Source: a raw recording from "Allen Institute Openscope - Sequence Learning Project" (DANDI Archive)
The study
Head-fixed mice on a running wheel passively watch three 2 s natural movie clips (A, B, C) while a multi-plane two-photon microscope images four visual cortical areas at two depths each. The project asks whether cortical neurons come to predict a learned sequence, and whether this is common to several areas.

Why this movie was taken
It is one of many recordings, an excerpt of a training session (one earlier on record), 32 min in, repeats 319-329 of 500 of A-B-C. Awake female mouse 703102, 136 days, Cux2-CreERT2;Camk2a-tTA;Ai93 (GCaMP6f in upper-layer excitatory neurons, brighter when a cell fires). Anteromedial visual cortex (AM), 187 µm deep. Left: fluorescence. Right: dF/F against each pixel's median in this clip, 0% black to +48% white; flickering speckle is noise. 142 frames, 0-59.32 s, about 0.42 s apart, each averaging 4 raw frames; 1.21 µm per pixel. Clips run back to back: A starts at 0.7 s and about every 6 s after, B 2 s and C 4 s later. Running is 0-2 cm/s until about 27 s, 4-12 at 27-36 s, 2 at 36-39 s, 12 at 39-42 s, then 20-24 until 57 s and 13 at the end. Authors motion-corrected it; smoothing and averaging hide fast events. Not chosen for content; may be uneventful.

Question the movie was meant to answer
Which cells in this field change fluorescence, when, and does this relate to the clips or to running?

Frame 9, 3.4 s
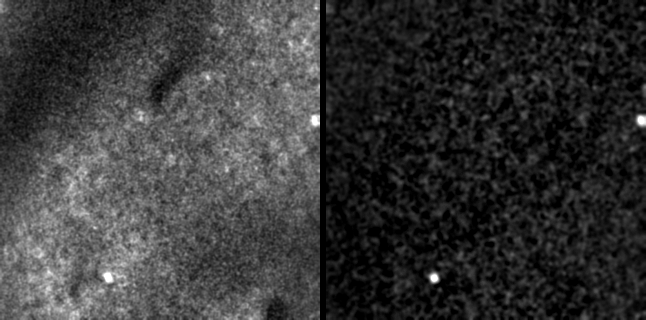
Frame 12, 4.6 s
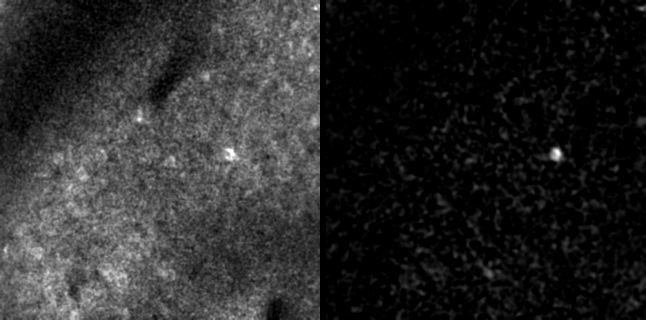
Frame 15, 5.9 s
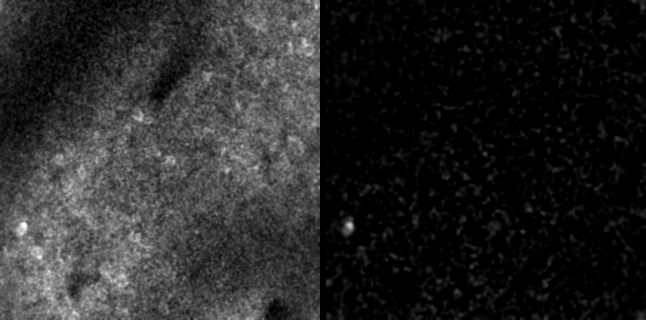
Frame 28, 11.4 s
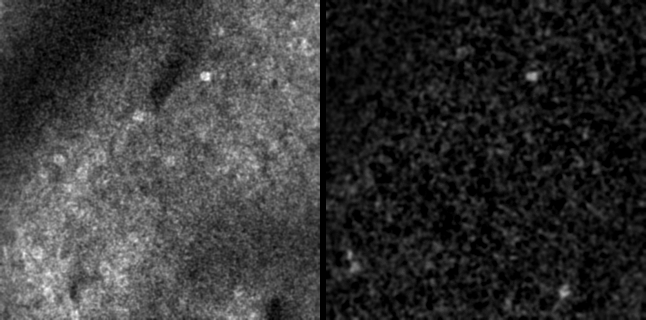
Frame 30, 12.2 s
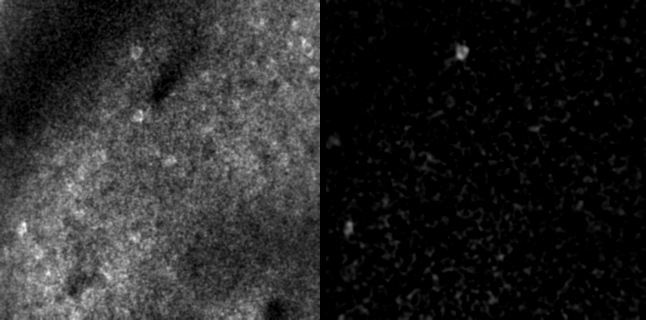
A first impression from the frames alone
The B-onset neuron sometimes begins to brighten at or slightly before the change from A to B, making it the best prediction candidate here. Seen: this soma fires around the start of all ten B clips. A signal is already present at 14.7, 20.6, 38.7 (weak), 44.6 and 50.5 s (very faint), within about 0.2 s of the nominal A-to-B change and sometimes nominally before it. Saturation comes 0.4 to 0.8 s later. Known: visual latency plus GCaMP6f rise should delay a purely B-driven signal. Inference: the cell may respond to the last images of A and then to B, or may anticipate B after training. The random-order control in the summary covers the end-of-B and early-A cells and says nothing about this one, so its dependence on A coming first is open. Frame averaging of 0.42 s and approximate clip times could account for the lead.

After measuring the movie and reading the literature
Clip-B neuron mostly follows, rarely precedes, the clip
A mouse visual neuron that seemed to anticipate a learned movie clip responds to that clip whatever is shown before it; it clearly started early on only 2 of the 22 repeats that followed clip A, too few to show prediction.

What cannot be tested here comes first: there is no pre-training recording of this field, no raw-rate data, and only ten random-order B trials, two of them after A. Learning is therefore untested.

Seen: one soma brightens at 10 of 10 A-to-B changes and is otherwise silent. As A always precedes B in that movie, it cannot separate a response to B from late A or anticipation.

The first reader thought no random-order evidence covered this cell. It does. A recording seven days later shows the same field (r 0.83) and soma (footprint r 0.87). The cell responds to B after grey (4 of 4), C (2 of 2), B (2 of 2) and A (2 of 2), three of these weakly. Clip B is sufficient; the learned order is not needed.

Those trials also set the clock. With labels at the start of each 0.42 s average, one onset about 0.25 s after B fits all 8 B trials that did not follow A, and 9 of 10 main-movie repeats. The listed leads at 14.7, 20.6, 38.7 and 50.5 s need no activity before B: averaging, with frames running past the change, produces them. Clipping also inflates early brightness, so unclipped edge pixels were used.

Averaging does not explain two trials: 44.8 s in the main movie and 2.8 s in random order reject that onset strongly, and reject +0.10 s too. Two others, random 56.8 s and day 142 32.8 s, are only somewhat early. So 2 of 22 A-to-B trials are clearly early, against 0 of 8 other B trials, a difference expected by chance about half the time. An earlier rank test gave p 0.022, but it was post hoc and a centroid measure does not repeat it. One of 4 A endings without B gave an event, three gave none.

The two early starts may be drive by A's final images, spontaneous firing or, least likely, prediction; the cause is untested. Against prediction, the day 142 ordered session, after more training, has 0 of 10 clear leads, with cell identity there probable only. Running is not required, since the random-order mouse was still, though 44.8 s came in fast running.

The record reports no cell-level result and no dataset paper was found. The nearest paper opened, PMC10849505, finds more V1 cells peaking at onsets or just before transitions after training. What remains new is modest: one AM cell whose clip-onset response, followed from ordered to random presentation, does not depend on the trained predecessor. The claim extends to this cell only.

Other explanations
1. Learned anticipation of B (about 8%). For: both clear early starts, and one A-to-C event, follow A. Against: 20 of 22 A-to-B trials show no clear lead, none of 10 on day 142 after more training, and 3 of 4 A endings without B are silent.
2. Late-A images sometimes drive the cell (about 50% for the two early trials). Same evidence; cannot be told from 1 here. The same silent endings count against reliable late-A drive.
3. Spontaneous firing happening to fall near the change (about 35% for the early trials). For: 2 of 22 against 0 of 8 is not significant. Against: no event over 4 sd outside 1.5-3.3 s after A in the main movie.
4. Running or arousal (about 10%, contributor). For: 44.8 s falls in fast running. Against: running is 0 in the random-order movie.
5. Motion, neighbour or clock slip (under 5%). Footprints match; another cell is not shifted at 44.8 s.

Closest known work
Nearest opened: PMC10849505 (opened in part). L2/3 V1 two-photon imaging with ABCD training; after training more cells peak at or near onset or immediately before the next transition (Fig. 5). Same: passive sequence training, L2/3 calcium imaging, activity at transitions. Differs: V1, 250 ms images, population peak bins. Left as new: only that one AM cell, tracked into random order, keeps its B-onset response without A.
PMC13496207 (opened in part): prestimulus ramping in visual and parietal cortex exists in naive mice and is read as intrinsic timing. Same caution; stimuli differ and have grey gaps.
PMC8397750 (not opened, abstract): V1 movie responses are sparse episodes, stable in time and variable in gain. Resembles this cell; area differs.
PMC10619982 (not opened, abstract): cells firing at specific movie segments; does not address this order training in its abstract.

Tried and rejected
The rank test on best-fit onsets in random order (both A-to-B trials earliest of 10, p 0.022) was demoted: it was chosen after looking, 0.022 is its minimum, fitted intervals overlap, and a check shows that only one of the two trials is clearly early. Response centroids do not reproduce the ranking: A-to-B +0.09 and +0.24 s, but one B-to-B trial is also +0.09 s.
Peak-normalised fractions in the main movie were set aside for clipping; halo pixels were used.
Label alternatives: centre gives a main-movie median of -0.17 s, end -0.36 s. End is implausible because it would put responses to unpredictable B before B; centre would put them near 0 s. The label convention stays an inference; the within-session comparison of trials does not depend on it.
Registration failed once on a library option and was redone. In day 142 the cell identity is probable only (plane r 0.54, footprint r 0.71); a bright later-firing neighbour was excluded.

